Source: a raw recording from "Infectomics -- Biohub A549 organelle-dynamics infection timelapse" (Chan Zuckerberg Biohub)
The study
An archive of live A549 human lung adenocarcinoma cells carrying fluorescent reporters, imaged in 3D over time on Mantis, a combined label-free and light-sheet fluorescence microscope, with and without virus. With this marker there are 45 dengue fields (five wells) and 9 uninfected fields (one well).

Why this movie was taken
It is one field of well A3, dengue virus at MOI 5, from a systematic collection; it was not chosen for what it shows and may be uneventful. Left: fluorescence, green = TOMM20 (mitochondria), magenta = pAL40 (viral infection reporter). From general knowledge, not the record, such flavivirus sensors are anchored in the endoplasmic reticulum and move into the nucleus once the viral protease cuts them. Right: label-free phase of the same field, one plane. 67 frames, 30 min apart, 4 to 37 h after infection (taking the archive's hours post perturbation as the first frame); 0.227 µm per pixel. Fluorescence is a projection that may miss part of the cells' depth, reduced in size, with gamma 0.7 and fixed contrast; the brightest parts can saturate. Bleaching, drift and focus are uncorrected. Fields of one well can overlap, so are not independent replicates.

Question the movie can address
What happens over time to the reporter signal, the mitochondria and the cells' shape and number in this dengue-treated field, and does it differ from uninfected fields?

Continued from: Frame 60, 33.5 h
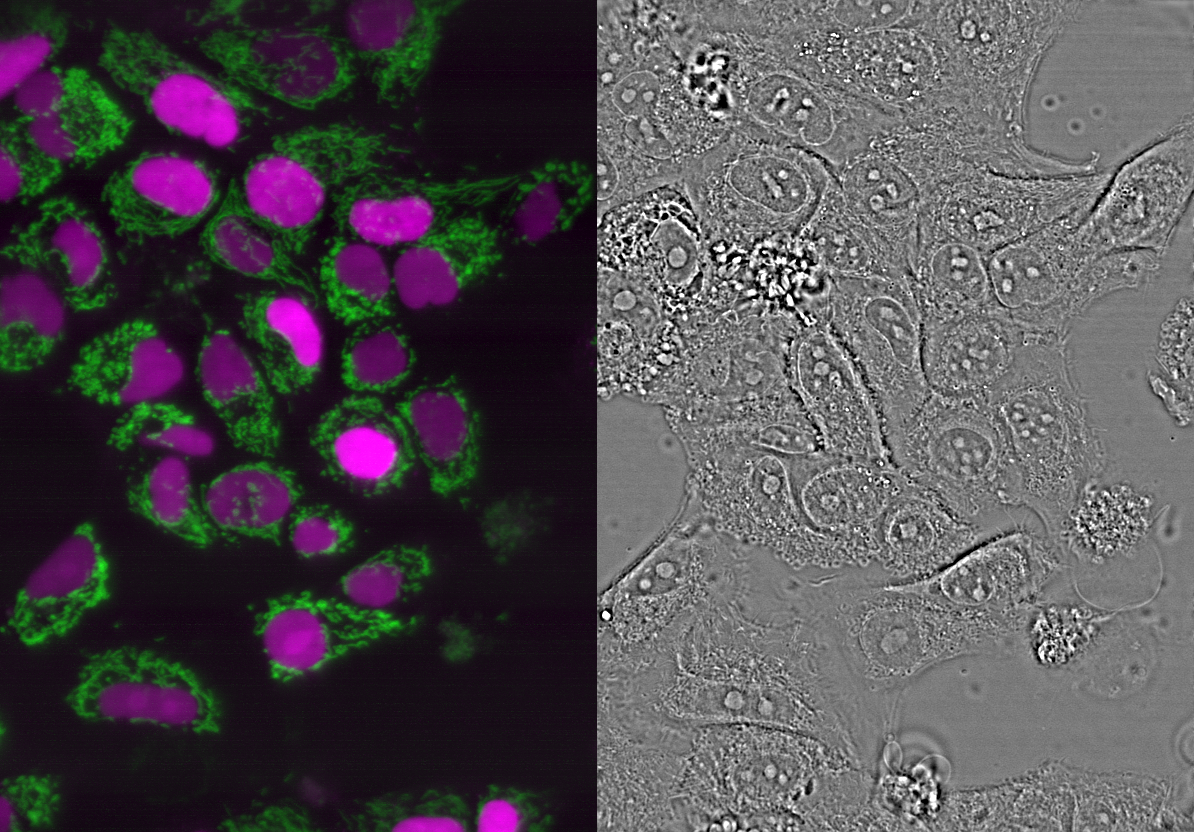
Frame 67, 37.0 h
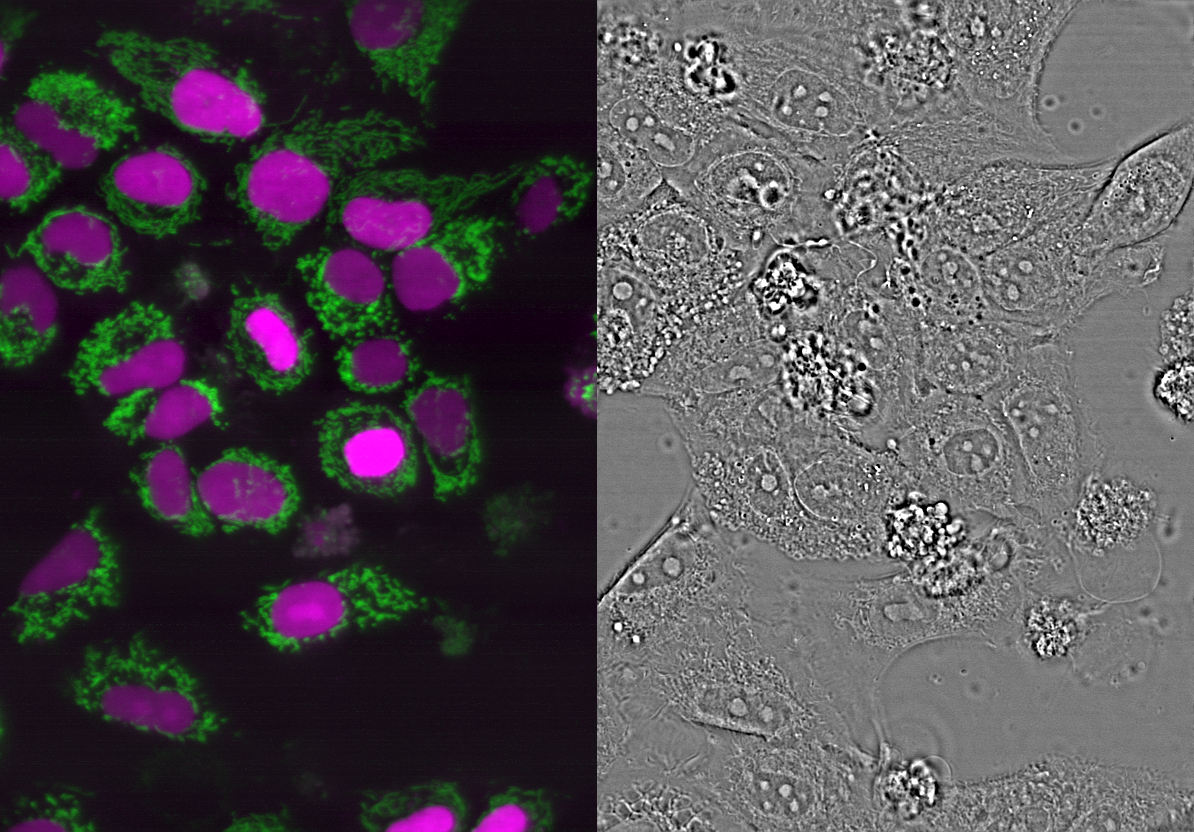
Death now becomes the dominant event: at least six cells die in 3.5 h and no division is visible. A weakly filled cell beside the previous corpse still has threadlike mitochondria at 34.0 h, but is a blebbing mass without nuclear reporter by 34.5 h, when a cell at the opposite field edge also blebs. The narrow cell below the corpses and a small island-edge cell follow between 35.0 and 36.0 h, and a dim upper cell by 36.5 h. The survivor below the island blebs at 35.0 h and loses its reporter by 36.0 h, so its recovery was only temporary. Rapid apoptosis with membrane leakage remains likely.

Kinship seems to matter. The weakly filled cell is the sister of the cell that died at 33.0 h, both born at 13.5 h, and the survivor and the small edge cell are sisters born at 23.0 h; each pair dies within about 1.5 h. Inherited infection or damage could set that timing, although neighbours also share surroundings. The island's dying cells had dim to moderate reporter while intensely filled cells persist, so strong nuclear signal does not forecast early death, though many moderate cells also live.

Uninfected fields of the same age hold only a few corpses and do not deteriorate, while two other dengue fields do, so the deaths probably result from dengue treatment, directly or indirectly. The vacuolated edge cell loses its largest vacuoles and its mitochondria close around the nucleus again. Mitochondria in several lower survivors look short and thick or punctate, but upper cells keep threads.

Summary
Dengue builds its replication sites on the endoplasmic reticulum, where its protease should cut pAL40 loose to enter the nucleus, while TOMM20 shows the mitochondrial network. At 4 h the spread A549 cells hold reporter mainly in the cytoplasm, often as puncta, with faint nuclear haze. From 7.0 h nuclei begin to fill, strongly in a lower group by 10.5 h and in most cells by 18.0 h. The typical nuclear-to-cytoplasmic ratio climbs from about 0.5 at 4 h to 1 at 10.5 h and above 4 at 18 h. In single interphase cells (13.0–15.5 h) the cytoplasm loses reporter as the nucleus gains it, which fits release and import better than new synthesis.

The cells keep dividing: about fifteen divisions are visible, most by 23.5 h and the last at 32.0 h. Reporter disperses at each nuclear envelope breakdown and returns afterwards, while mitochondria break into short pieces and later recover. The first clear death comes at 21.0 h. Corpses appear at the field margins from 22–25 h, one cell dies at 28.5 h and one at 33.0 h, and at least six die between 34 and 37 h, usually as blebbing masses that lose nuclear reporter. Several lower and edge cells become coarsely vacuolated around 25–34 h, and most flatten again.

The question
Largely answered for the reporter, partly for the rest. Here reporter moves from cytoplasm to nucleus (compare 4.0, 10.5 and 18.0 h) and stays there to 37.0 h. In three uninfected fields nuclei stay at about half the cytoplasmic level throughout, and no measured nucleus reached 1.5 times its cytoplasm; two other dengue fields fill as this one does. A similar sensor in other dengue-infected cells starts at about 8 h and is half-maximal at about 14 h [PMC9640912]. Cleavage after infection is therefore well supported and spontaneous leakage is not, although no cleavage-resistant sensor is shown.

Cell number rises through division until about 23.5 h, then falls late as deaths outpace divisions. Blebbing, rough areas grow with time in all three dengue fields but not in the uninfected ones, which hold only a few corpses, so the late deaths are probably due to dengue treatment. The uninfected fields are from one well and may overlap, so this is not replicated.

Mitochondria remain mostly threadlike here and in uninfected fields. Several lower survivors have short, thick or punctate ones at 37.0 h, a difference seen only by eye; lasting elongation is not evident. TOMM20 dims strongly in uninfected fields too, so dimming alone is not a dengue effect.

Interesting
1. Two sisters born at 5.0 h filled their nuclei about two hours apart, some 7–9 h after mitosis, yet later daughters inherited their parent's level: an intensely filled cell gave intense daughters by 22.5 h, its weakly filled neighbour dim ones that became moderate. Nuclear signal may thus record past cleavage as much as current protease activity. I am fairly sure of the pattern. Lineage tracking with a cleavage-resistant sensor and a chromatin marker would test it.

2. Late deaths ran in sister pairs: those born at 13.5 h died at 33.0 and 34.5 h, those born at 23.0 h at 35.0 and 36.0 h. All had dim to moderate reporter, while intensely filled cells survived to 37.0 h. Brightness may reflect sensor expression more than viral load, and inherited infection or damage may time death. Confidence is low, with few cells that are also neighbours. Relate kinship and pre-death nuclear fraction to fate across wells, with a caspase reporter and staining for viral RNA.

3. Filled nuclei became lobed or indented, then smoothed, and one such cell divided at 20.0 h. Crowding and traction probably contribute, though replication compartments remain possible. Confidence is moderate for reversibility, low for cause. Image lamin with a viral replication marker, and inhibit myosin or dynein.

